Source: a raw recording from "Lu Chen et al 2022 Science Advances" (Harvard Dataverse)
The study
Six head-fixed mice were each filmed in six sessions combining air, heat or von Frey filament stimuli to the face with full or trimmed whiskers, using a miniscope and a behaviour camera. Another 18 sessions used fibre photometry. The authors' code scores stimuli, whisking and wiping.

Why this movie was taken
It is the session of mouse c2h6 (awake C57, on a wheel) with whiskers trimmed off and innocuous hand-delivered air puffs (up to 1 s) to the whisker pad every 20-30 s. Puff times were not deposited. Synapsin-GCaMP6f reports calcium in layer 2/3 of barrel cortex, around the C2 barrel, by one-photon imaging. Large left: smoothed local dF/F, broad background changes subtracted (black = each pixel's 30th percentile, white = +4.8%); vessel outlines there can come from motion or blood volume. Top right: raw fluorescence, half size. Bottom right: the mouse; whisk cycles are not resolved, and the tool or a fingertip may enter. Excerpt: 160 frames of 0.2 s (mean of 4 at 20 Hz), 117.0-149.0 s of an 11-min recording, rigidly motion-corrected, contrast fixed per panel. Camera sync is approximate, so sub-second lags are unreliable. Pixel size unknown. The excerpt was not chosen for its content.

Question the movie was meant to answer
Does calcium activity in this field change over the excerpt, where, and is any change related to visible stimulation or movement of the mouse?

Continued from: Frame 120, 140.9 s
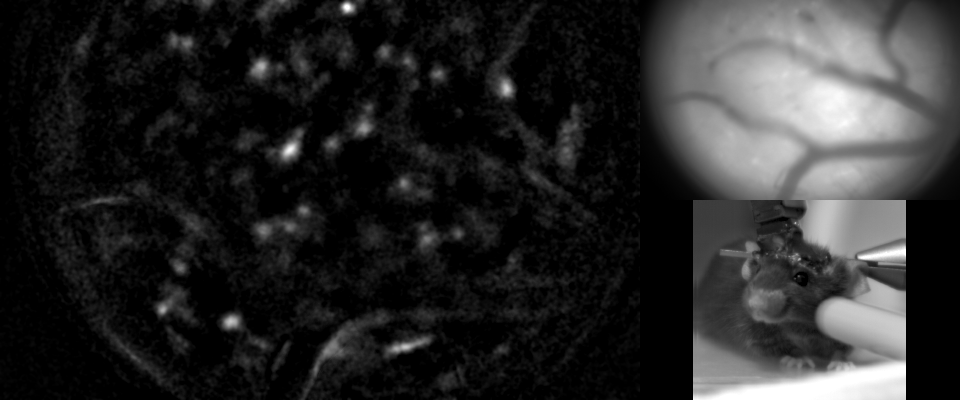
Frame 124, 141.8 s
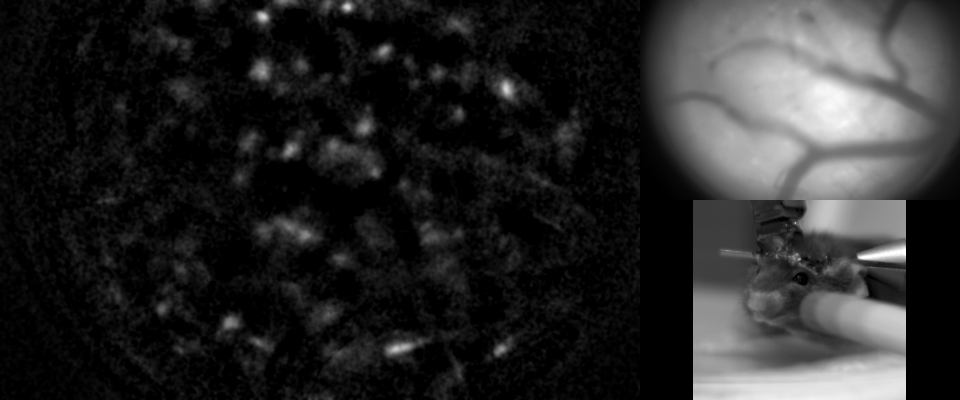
Layer 2/3 now gives its best-isolated candidate touch responses, in a handful of neurons and not a field-wide volley. The tool rests at the cheek with the eye open and the body still until 141.2 s. During that stillness a cell at the upper margin rises from dim at 140.9 s to clearly bright at 141.2 s and peaks by 141.4-141.6 s. A neighbouring upper-field cell and one mid-field spot also grow over this time. Their start before the blink and turn makes those movements an unlikely trigger; touch, air or chance remain. The eye is shut at 141.4-141.6 s as the trunk blurs, then reopens by 141.8 s as the tool withdraws and the body swings to the other side. A blink joined to a turn suggests an aversive reaction to a puff or contact.

During and after the blink, gains and losses are about equal: another mid-field spot appears and a cell near the lower rim strengthens by 141.6 s, where touch, movement and arousal overlap. A glow wider than a soma grows in mid-field from 141.6 s, perhaps neuropil or several blurred cells. The brightest mid-field cell and those beyond the lower vessel dim, as expected when spiking slows. Raw fluorescence does not rise, so no uniform response is hidden.

The streak I doubted beside the lower vessel outlasts the fading vessel edges, so it may be neuronal after all.

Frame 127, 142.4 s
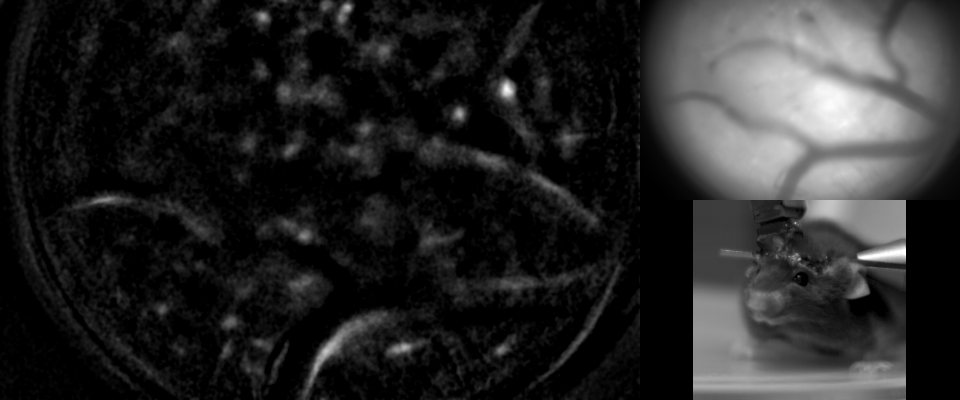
Layer 2/3 does not build its possible touch response into a field-wide volley; instead, most cells active during contact decline while a few keep firing. The tool is gone by 142.0 s, and the mouse, its eye open, draws its trunk back behind the fixed head, with trunk and limbs still blurred. Near the upper vessels, one cell stays bright throughout and a neighbour strengthens from 142.2 s, probably through repeated spiking. Several upper and mid-field cells dim, and the broad mid-field glow persists to 142.2 s before fading, consistent with slowing spikes and calcium clearance. Movement and the after-effect of a puff cannot be separated here.

Vessel edges and rim arcs appear together by 142.2 s, with the body swing. This favours brain displacement over blood volume, and a focus shift could also have dimmed some cells. The compact streak beyond the lower vessel weakens in place as those edges brighten, further supporting a neuronal origin. The new haze beside that vessel is doubtful as firing.

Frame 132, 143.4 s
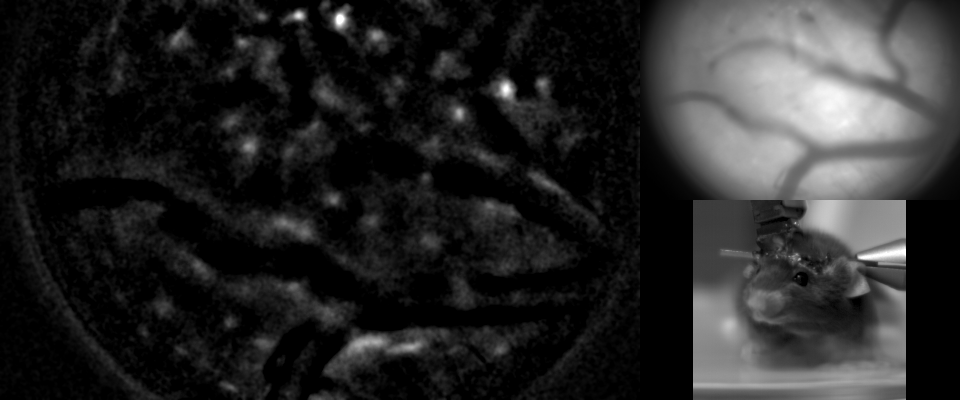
Layer 2/3 gains activity again in patches after the tool has left, with a few cells strengthening and no single delayed volley. At the upper margin, one cell climbs from 142.2 s out of a group of weaker spots and stays bright, and a neighbour joins by 143.0-143.4 s, which suggests repeated spiking. Near the upper branch vessel, the persistent cell keeps its signal while the spot beside it rises to about 142.8 s and then weakens. From 142.6 s more compact cells brighten than dim, starting about a second after the blink. The limbs are blurred throughout and the trunk swings to the other side of the fixed head by 143.2 s, with the eye open, so movement or arousal is a likely driver, although a lingering puff effect cannot be excluded. Raw fluorescence falls slightly, so nothing uniform accompanies these cells.

The lower vessels darken from 142.8-143.0 s along most of their length as they widen by roughly a tenth, while the rim arcs fade. This follows the blink and renewed movement near 141.4 s by about 1.5 s, again consistent with hyperaemia. The upper vessel keeps its width, so the bright edge left along it reflects displacement. The diffuse glow between vessels is probably partly background subtraction.

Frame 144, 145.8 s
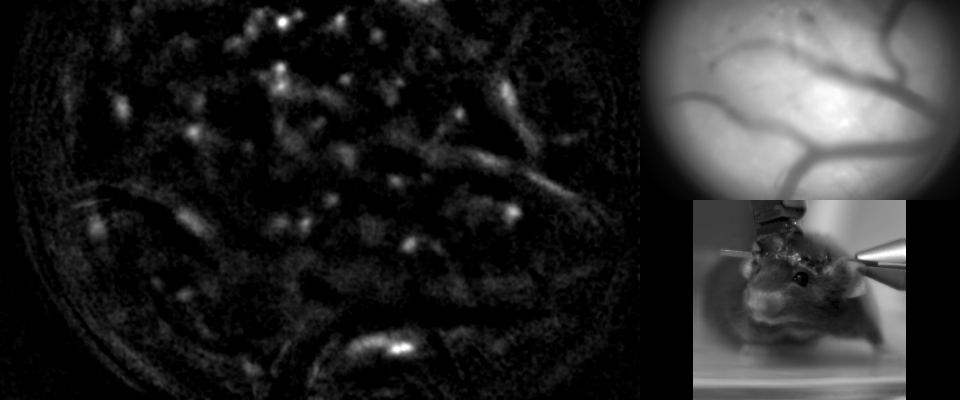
Layer 2/3 hands its activity to another set of neurons while the mouse moves, pauses briefly and turns again. Between the vessels, one cell brightens by 144.2 s, stays bright to about 145.2 s, then declines, suggesting a burst followed by calcium clearance. At the upper margin, the long-active cell fades as its neighbour strengthens from 144.2 s. Below them, a pair builds from about 145.0 s and is clear by 145.8 s. A forepaw looks planted at 144.6 s before the trunk swings sideways from 145.0 s. The eye stays open and no puffer is visible, so ongoing movement, arousal or spontaneous turnover is likelier than touch.

The lower vessels stay wide, about a quarter or more above rest in the two lower branches, until 144.8 s and then narrow steadily as their dark bands clear, so delayed hyperaemia is subsiding. The rim arcs appear with the body swing and raw fluorescence rises by about 4%, so displacement or refocusing acts at the same time. The persistent upper-branch cell stretches into a vessel-aligned streak, so its late signal is doubtful. Beyond the lower vessel, the streak sharpens into a bright, soma-like spot, supporting a neuronal origin, although refocusing may contribute.

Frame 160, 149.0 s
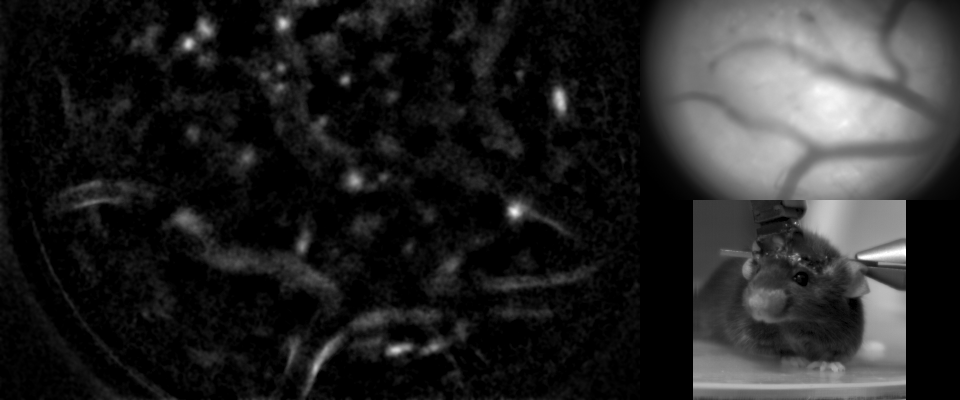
Layer 2/3 passes through another broad but patchy bout of firing as the mouse stops, then thins to fewer cells at rest. The trunk is settling at 146.4 s and the paws are planted from 146.8 s, with no tool visible. Between the large vessels, one cell is bright by 146.4 s and holds until 148.4 s before weakening, which suggests sustained spiking. Many upper-field and mid-field cells are active by 146.8-147.4 s, an upper-margin pair builds until about 148.0 s, and most others fade by 149.0 s. As in the bouts near 123 and 134 s, activity is already high before the stop and decays over about two seconds of rest, so slowly fading arousal or the after-effect of movement fits as well as postural touch. A spot beyond the upper branch vessel appears only during stillness, so it is probably spontaneous.

The lower vessel stays dark and wide until 148.0 s and narrows and brightens by 149.0 s, about two seconds after the stop. This supports blood-volume recovery.

Across the excerpt, activity changes cell by cell, mostly lagging movement by a second or more. Neither tool contact evokes an immediate field-wide response, although the strongest recruitment began as the first tool left.

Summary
Puffs that move stubs, fur or skin activate mechanoreceptors, whose signals reach layer 2/3 through brainstem, thalamus and layer 4; movement and arousal also modulate these neurons. GCaMP6f reports their spiking as rises lasting several tenths of a second, so prolonged brightness suggests repeated bursts. Activity was sparse at rest (117.0 s), spread among scattered cells over the second or two after the mouse moved (118-120.4 s), and turned over during a tool visit (about 120.6-122.0 s). The broadest recruitment of the excerpt began as that tool left (122.4-123.0 s), peaked as the mouse settled (123.4-123.8 s), and decayed to sparse, spontaneous-looking firing (126-129.1 s). Movement from 129.3 s brought shifting groups of active cells and a second broad bout (133.7-134.1 s). A second tool visit (140.3-141.8 s) brought a few cell onsets, then a blink and a body turn. A last bout was under way before the stop near 147 s and thinned by 149.0 s. The lower vessels widened and darkened about two seconds after movement and narrowed at rest, probably hyperaemia; the upper vessel and rim mainly showed displacement.

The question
Partly. Activity clearly changes, cell by cell, across the upper field, mid-field and tissue beyond the lower vessel (compare 117.0, 123.6, 128, 134 and 149.0 s). It is related to movement with a lag: few sites are active late in rest, and their number follows movement by roughly one to three seconds. Turnover at rest (126-129.1 s) shows that visible movement is not required. Neither tool visit evokes an immediate field-wide response, and raw fluorescence, which keeps uniform changes, stays flat during both contacts. The best touch candidates are an upper-margin cell and a few others rising by 141.2 s, with the tool at the cheek and the mouse still, before the blink. The broad bout from 122.4 s could be a delayed reaction to the first visit, but movement overlaps. Two visits without puff times cannot establish or exclude a sensory response. Field-wide raw rises of several per cent after movement track displacement of the field's rim, so they are not secure evidence of neuropil calcium.

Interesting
Spots at apparently the same places beyond the lower vessel are bright at 120.4-122.6 and 133.3 s, and some again at 140.9 s, but not at 117.0 or 149.0 s. They may be neurons repeatedly engaged around movement. Confidence is moderate for recurrence, low for movement tuning. Extract single-cell traces over the full session and compare with wheel speed using time-shuffled controls.

The two largest vessel widenings (near 123.8 and 143.8 s, about 30% above rest in the lowest branch, against about 15-23% in other bouts) each peak about two seconds after a tool visit with a blink. In another trimmed mouse of the dataset, two tool visits with eye closure were followed by vessel darkening 1-2 s later. Blood flow may therefore report a puff or startle that the cells show only patchily. Confidence is low with two events and overlapping movement. Align vessel width to puff times and compare with movement of matched size.

Broad bouts peak near stops (123.6, 134, 147 s) but start before them, so slow decay of movement-related activity or arousal fits better than a response to stopping. Active-site counts rise as vessels widen, so neurovascular coupling or contamination by blood volume are both possible. Confidence is moderate for the order, low for the cause. Use two-photon imaging with an activity-independent fluorophore and motion tracking.

